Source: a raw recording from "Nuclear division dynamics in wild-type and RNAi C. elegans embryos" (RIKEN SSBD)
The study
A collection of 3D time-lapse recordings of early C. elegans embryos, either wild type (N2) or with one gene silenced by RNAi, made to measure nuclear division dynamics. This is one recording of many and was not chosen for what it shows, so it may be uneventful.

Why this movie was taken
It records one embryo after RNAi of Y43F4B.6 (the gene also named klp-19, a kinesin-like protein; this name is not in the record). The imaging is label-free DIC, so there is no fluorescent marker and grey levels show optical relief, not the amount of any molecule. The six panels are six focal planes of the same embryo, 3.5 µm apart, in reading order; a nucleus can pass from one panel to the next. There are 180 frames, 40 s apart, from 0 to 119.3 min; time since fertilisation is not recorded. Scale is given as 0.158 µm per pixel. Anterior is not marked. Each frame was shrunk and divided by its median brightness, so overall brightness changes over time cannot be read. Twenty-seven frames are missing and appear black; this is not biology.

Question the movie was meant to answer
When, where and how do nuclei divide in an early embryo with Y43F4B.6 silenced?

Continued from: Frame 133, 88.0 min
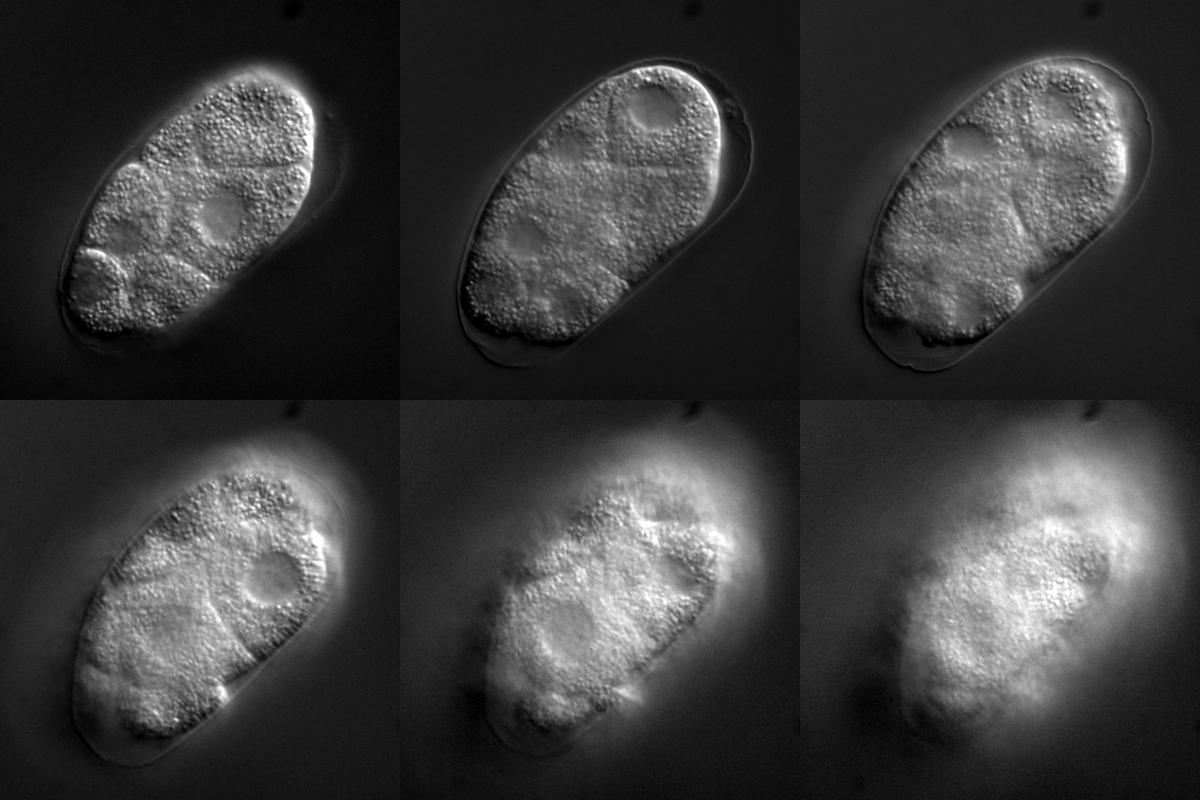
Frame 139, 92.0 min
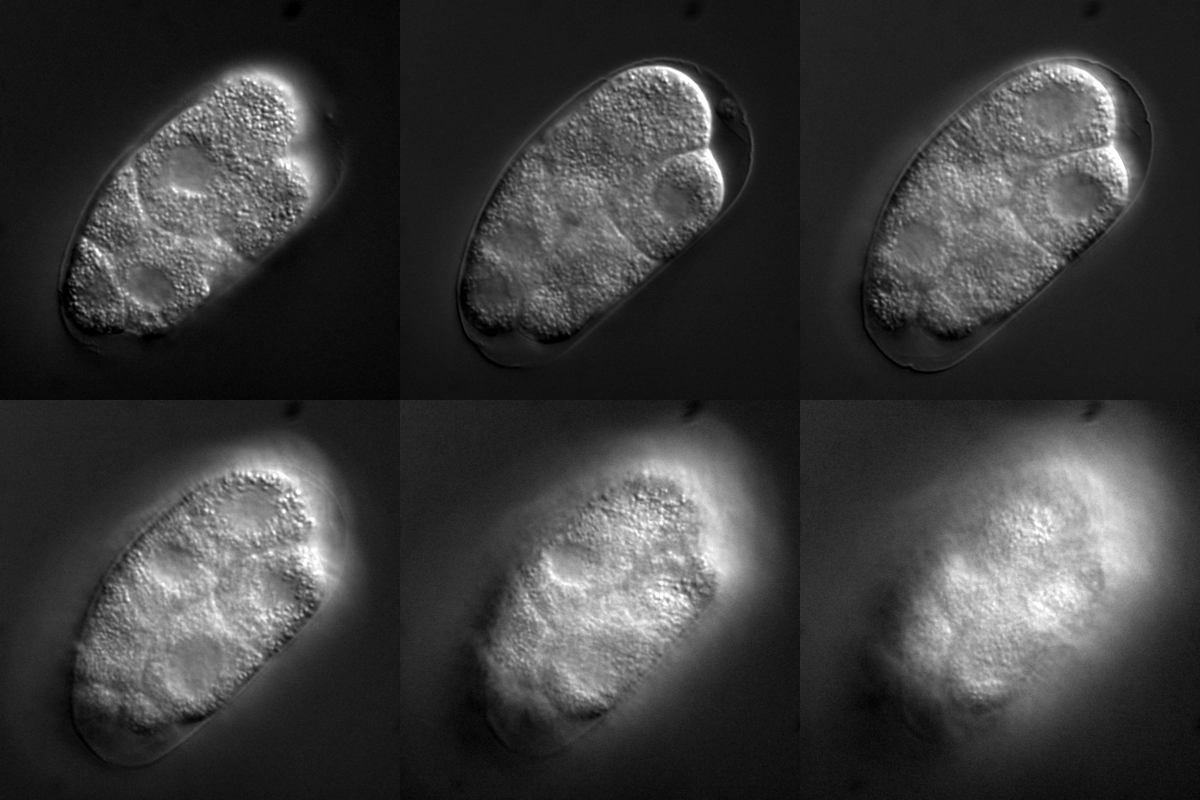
The embryo has rolled again about its long axis inside the eggshell, and its AB granddaughters now appear close to their next mitosis. Most of the turn falls between 88.6 and 90.0 min. Together, the mid-embryo nucleus at the top shifts toward one flank, that flank's nucleus drops deeper, the deepest nucleus rises, and the opposite flank's nucleus comes up by one to two planes. C's nucleus rises while those of E and P3 sink. The shell outline stays put, so neither refocusing nor eight separate migrations explains this. No spindle is visibly elongating, so unlike the earlier roll its cause is unclear; uneven cell rounding in a confined shell is one possibility.

A deep cleft appears between the two anterior AB granddaughters. Each side already has its own nucleus, so this is not cytokinesis but probably premitotic rounding. One anterior nucleus broadens and its rim softens by 92.0 min, perhaps nearing envelope breakdown; its neighbour stays sharp. Nothing yet tests klp-19's role in this division.

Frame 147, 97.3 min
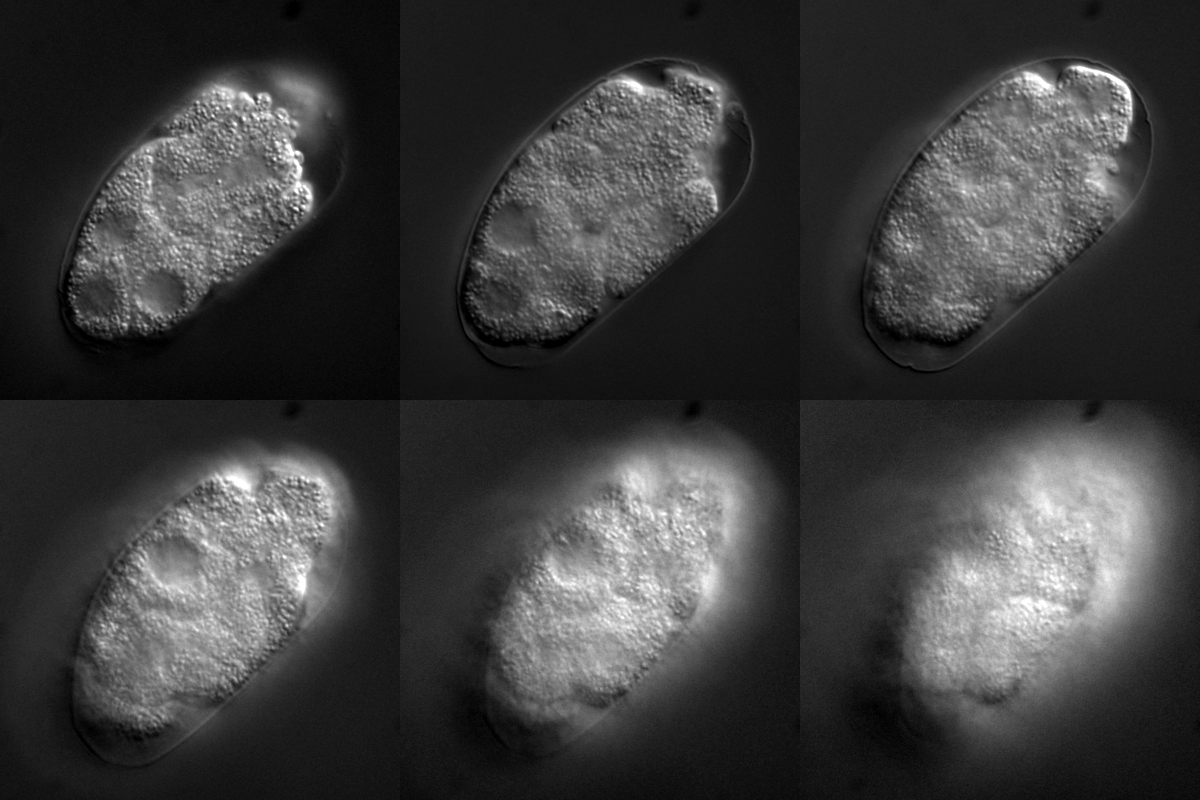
The AB granddaughters are dividing nearly together, while the P1-derived cells (MS, E, C and P3) probably remain in interphase, the usual wild-type order. The deep posterior AB nucleus fades by about 94 min. In the uppermost plane, the mid-embryo AB nucleus becomes a long clearing by 95.3–96.6 min, probably as its envelope breaks down and a spindle lengthens.

After a quiet start, the cells change shape abruptly between 95.3 and 96.6 min. The anterior AB cells lose their smooth curves and square off, and by 97.3 min a new notch cuts the anterior-pole cell in several planes, probably its cytokinetic furrow. The neighbouring cell's free flank is also indented. Small bulges along the upper anterior surface may be blebs from strong cortical contraction during anaphase; a link to klp-19 RNAi is unproven.

Several posterior nuclei stay round and become sharper or shift upward by 96.6 min, probably as dividing AB neighbours push their cells. Chromosome segregation remains unresolved, and no complete new boundaries are clear.

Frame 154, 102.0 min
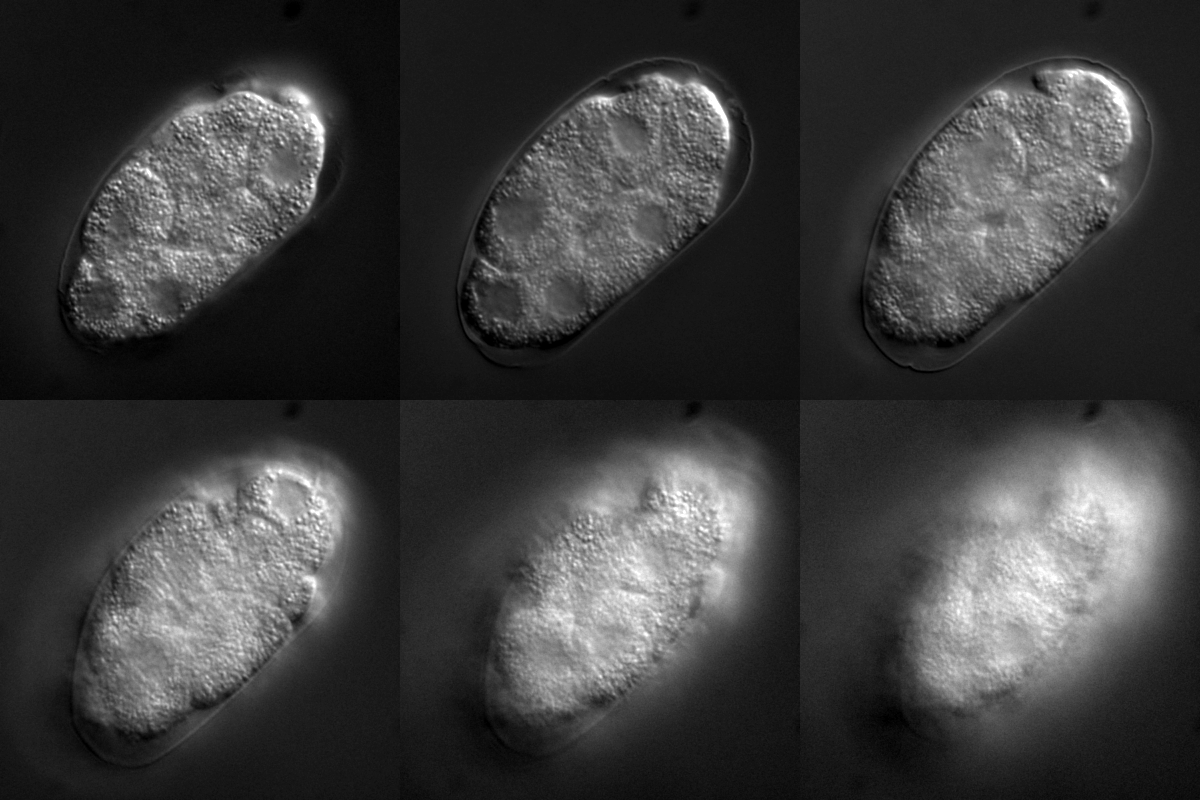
The AB lineage has probably completed most of its fourth round of divisions, bringing the embryo close to the 12-cell stage, though not every daughter can be counted. The anterior notch deepens at 98.0–98.6 min and becomes a cell boundary, so it was probably a true cytokinetic furrow. The anterior blebs shrink by 98.6 min and are almost gone by 100.6 min, as expected if they came from brief actomyosin contraction during division rather than lasting cortical damage.

Small clearings appear in several anterior cells from 98.6 min and become round, granule-free discs at different depths by 102.0 min. These are probably daughter nuclei swelling through import. None is visibly fragmented, but klp-19-related chromosome loss could still be hidden.

Posterior nuclei, presumably P1-derived, remain intact; one sinks into the second plane, probably as neighbours press on its cell. A large mid-embryo nucleus leaves the fourth plane, while a broad, diffuse clearing appears just above. It may have shifted upward or be nearing mitosis.

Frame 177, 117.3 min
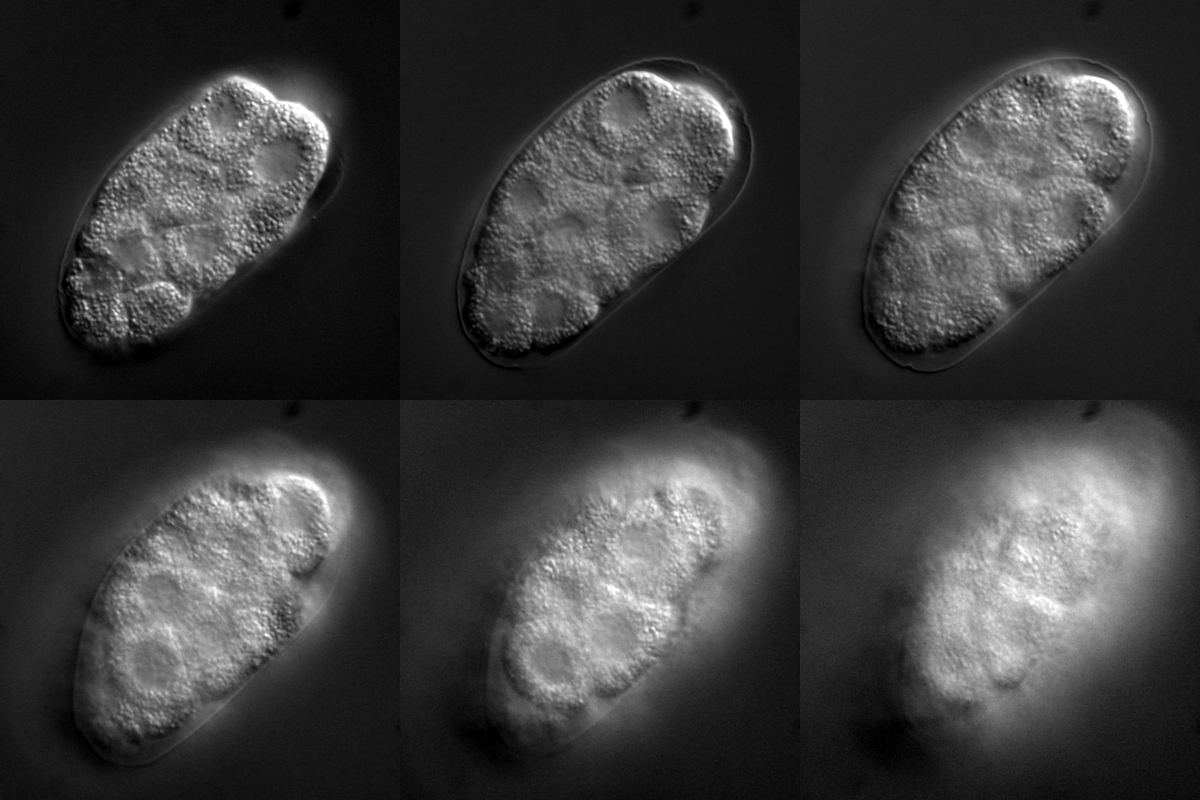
The P1-derived cells are now dividing in turn while the AB descendants stay in interphase, bringing the embryo past the 12-cell stage, although not every cell can be counted. By 104.6 min a cell on the mid-embryo flank, probably E or MS, has rounded up behind a deep cleft and its nucleus has become indistinct. By 109.3 min smaller rounded cells with nuclei occupy that region, so it has probably divided. One of the two nuclei near the posterior pole is also lost by then. By 114.6 min two small, sharply rounded cells sit side by side there, probably P3's daughters, D and P4, though a C daughter is possible.

The deep posterior nuclei become distinct discs by 114.6 min, and the anterior AB nuclei enlarge, probably through import. By 117.3 min the posterior cells have begun to flatten together.

The re-formed nuclei look mostly round and single, so divisions continue without gross nuclear fragmentation. RNAi strength is unknown, and subtle klp-19 segregation errors remain invisible.

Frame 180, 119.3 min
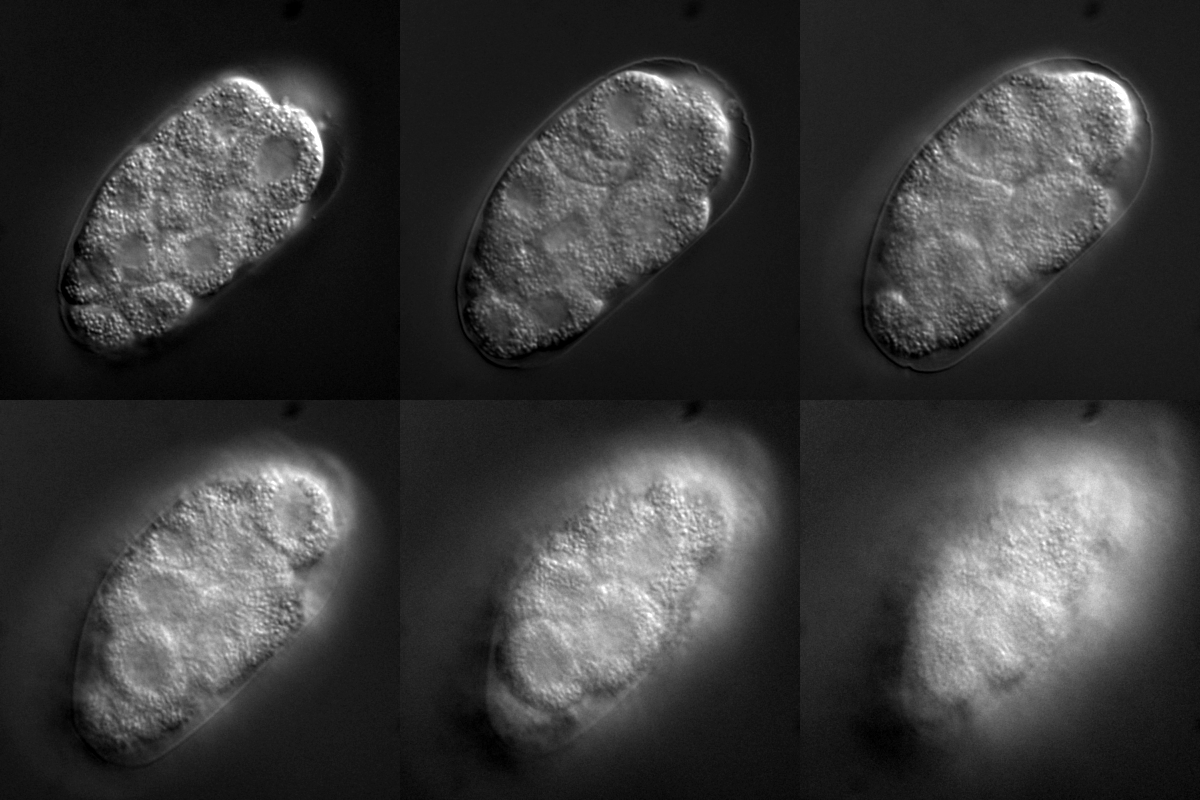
The AB descendants are probably starting their next, fifth round of division as the recording ends, while most P1-derived cells remain in interphase. The anterior-pole nucleus, distinct in the two upper planes at 117.3 min, nearly disappears from the top one and shrinks and softens below. A mid-embryo flank nucleus also loses its outline. These changes suggest envelope breakdown, although a shift in depth could contribute. Other anterior nuclei remain round, so entry is not perfectly synchronous.

Boundaries between anterior cells become more strongly curved and a flank cleft deepens, probably through mitotic rounding. Small bulges reappear at the anterior notch, as in the previous AB round, again suggesting cortical contraction. About 22 min separates the two rounds, close to the earlier AB intervals. No new furrow is resolved.

Two upper posterior nuclei sharpen, probably as they expand, and the presumed D and P4 remain small, separate cells. The embryo is thus still cycling after its earlier split nuclei, so any klp-19 defect has not stopped division, though incomplete RNAi or hidden chromosome losses cannot be excluded.

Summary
The zygote turned sperm-derived polarity and microtubule pulling into a series of oriented, unequal divisions. The cortex ruffled anteriorly from about 9 min and a pseudocleavage furrow formed by 20 min. The pronuclei met posteriorly at 23.3 min, then centred and rotated. Nuclear discs faded by 30.7 min, and cytokinesis from 33.3 min gave a large AB and a small P1.

The daughters did not rebuild normal nuclei. P1 held two smooth discs from about 40.7 min, pressed together with a straight boundary at 46–47.3 min, and AB's nucleus was lobed at first. P2 again showed two discs at 63.3–65.3 min. Each pair gave way to one clearing before the next mitosis. AB furrowed by 53.3 min with a skewing spindle, and P1 at 56.7 min along the anterior–posterior axis, giving a four-cell diamond. ABa furrowed at 74.0 min, with ABp at about the same time, then EMS at 79.3 and P2 at 82.0 min. AB granddaughters divided at about 97–102 min, and P1 descendants, probably including P3, at about 104–115 min. By 119.3 min some AB descendants were probably entering mitosis again.

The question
The movie answers when and where nuclei divide fairly well to eight cells. Furrows begin at about 33, 53, 57, 74, 79 and 82 min, AB lineage first, with unequal P0 and P2 divisions and normal axes. The 33.3 min frame shows the first furrow and 53.3 min the second. The pace is slow: P0 to AB takes about 20 min, against 13–15 min in three wild-type embryos and about 14–15 min in a second embryo with the same RNAi.

How they divide is only partly visible, but nuclear re-formation is abnormal. The 46.0–47.3 min frames show P1's divided nucleus and 65.3 min shows P2's, whereas matched wild-type cells had single round nuclei. This fits the lagging chromosomes reported after KLP-19 depletion (PMC10634869). However, chromosomes are unseen, knockdown is unmeasured, and the second RNAi embryo showed single nuclei, apart from a briefly irregular AB nucleus, so the link to Y43F4B.6 is suggestive only. From eight cells on, the nuclei that could be followed looked mostly single; identities and counts are uncertain there.

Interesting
1. P1 and P2 each had a divided nucleus. Missegregated chromosomes may have been wrapped separately, or the parental genomes may have failed to merge, as in the 'paired nuclei' phenotype (PMC7544505). I am confident of the two discs in P1, fairly confident in P2, and unsure of the cause. Histone and nuclear-envelope markers from the first anaphase, in many RNAi embryos, would separate these.

2. The two-cell stage was about 5–7 min longer than in controls, although the time from pronuclear meeting to the first furrow, about 10 min, was near normal. Missegregated chromosomes could delay the next mitosis, or this embryo may just have been slow. Confidence in the delay is high, in the cause low. Removing a checkpoint kinase in the same RNAi background would test it.

3. The embryo rolled about its long axis twice (70.6–73.3 and 88.6–90.0 min). Lengthening spindles may explain the first; the second came without visible spindle elongation. I am fairly confident of the rolls, not their cause. Tracking membranes and cortical myosin in 3D, with and without eggshell compression, would test it.

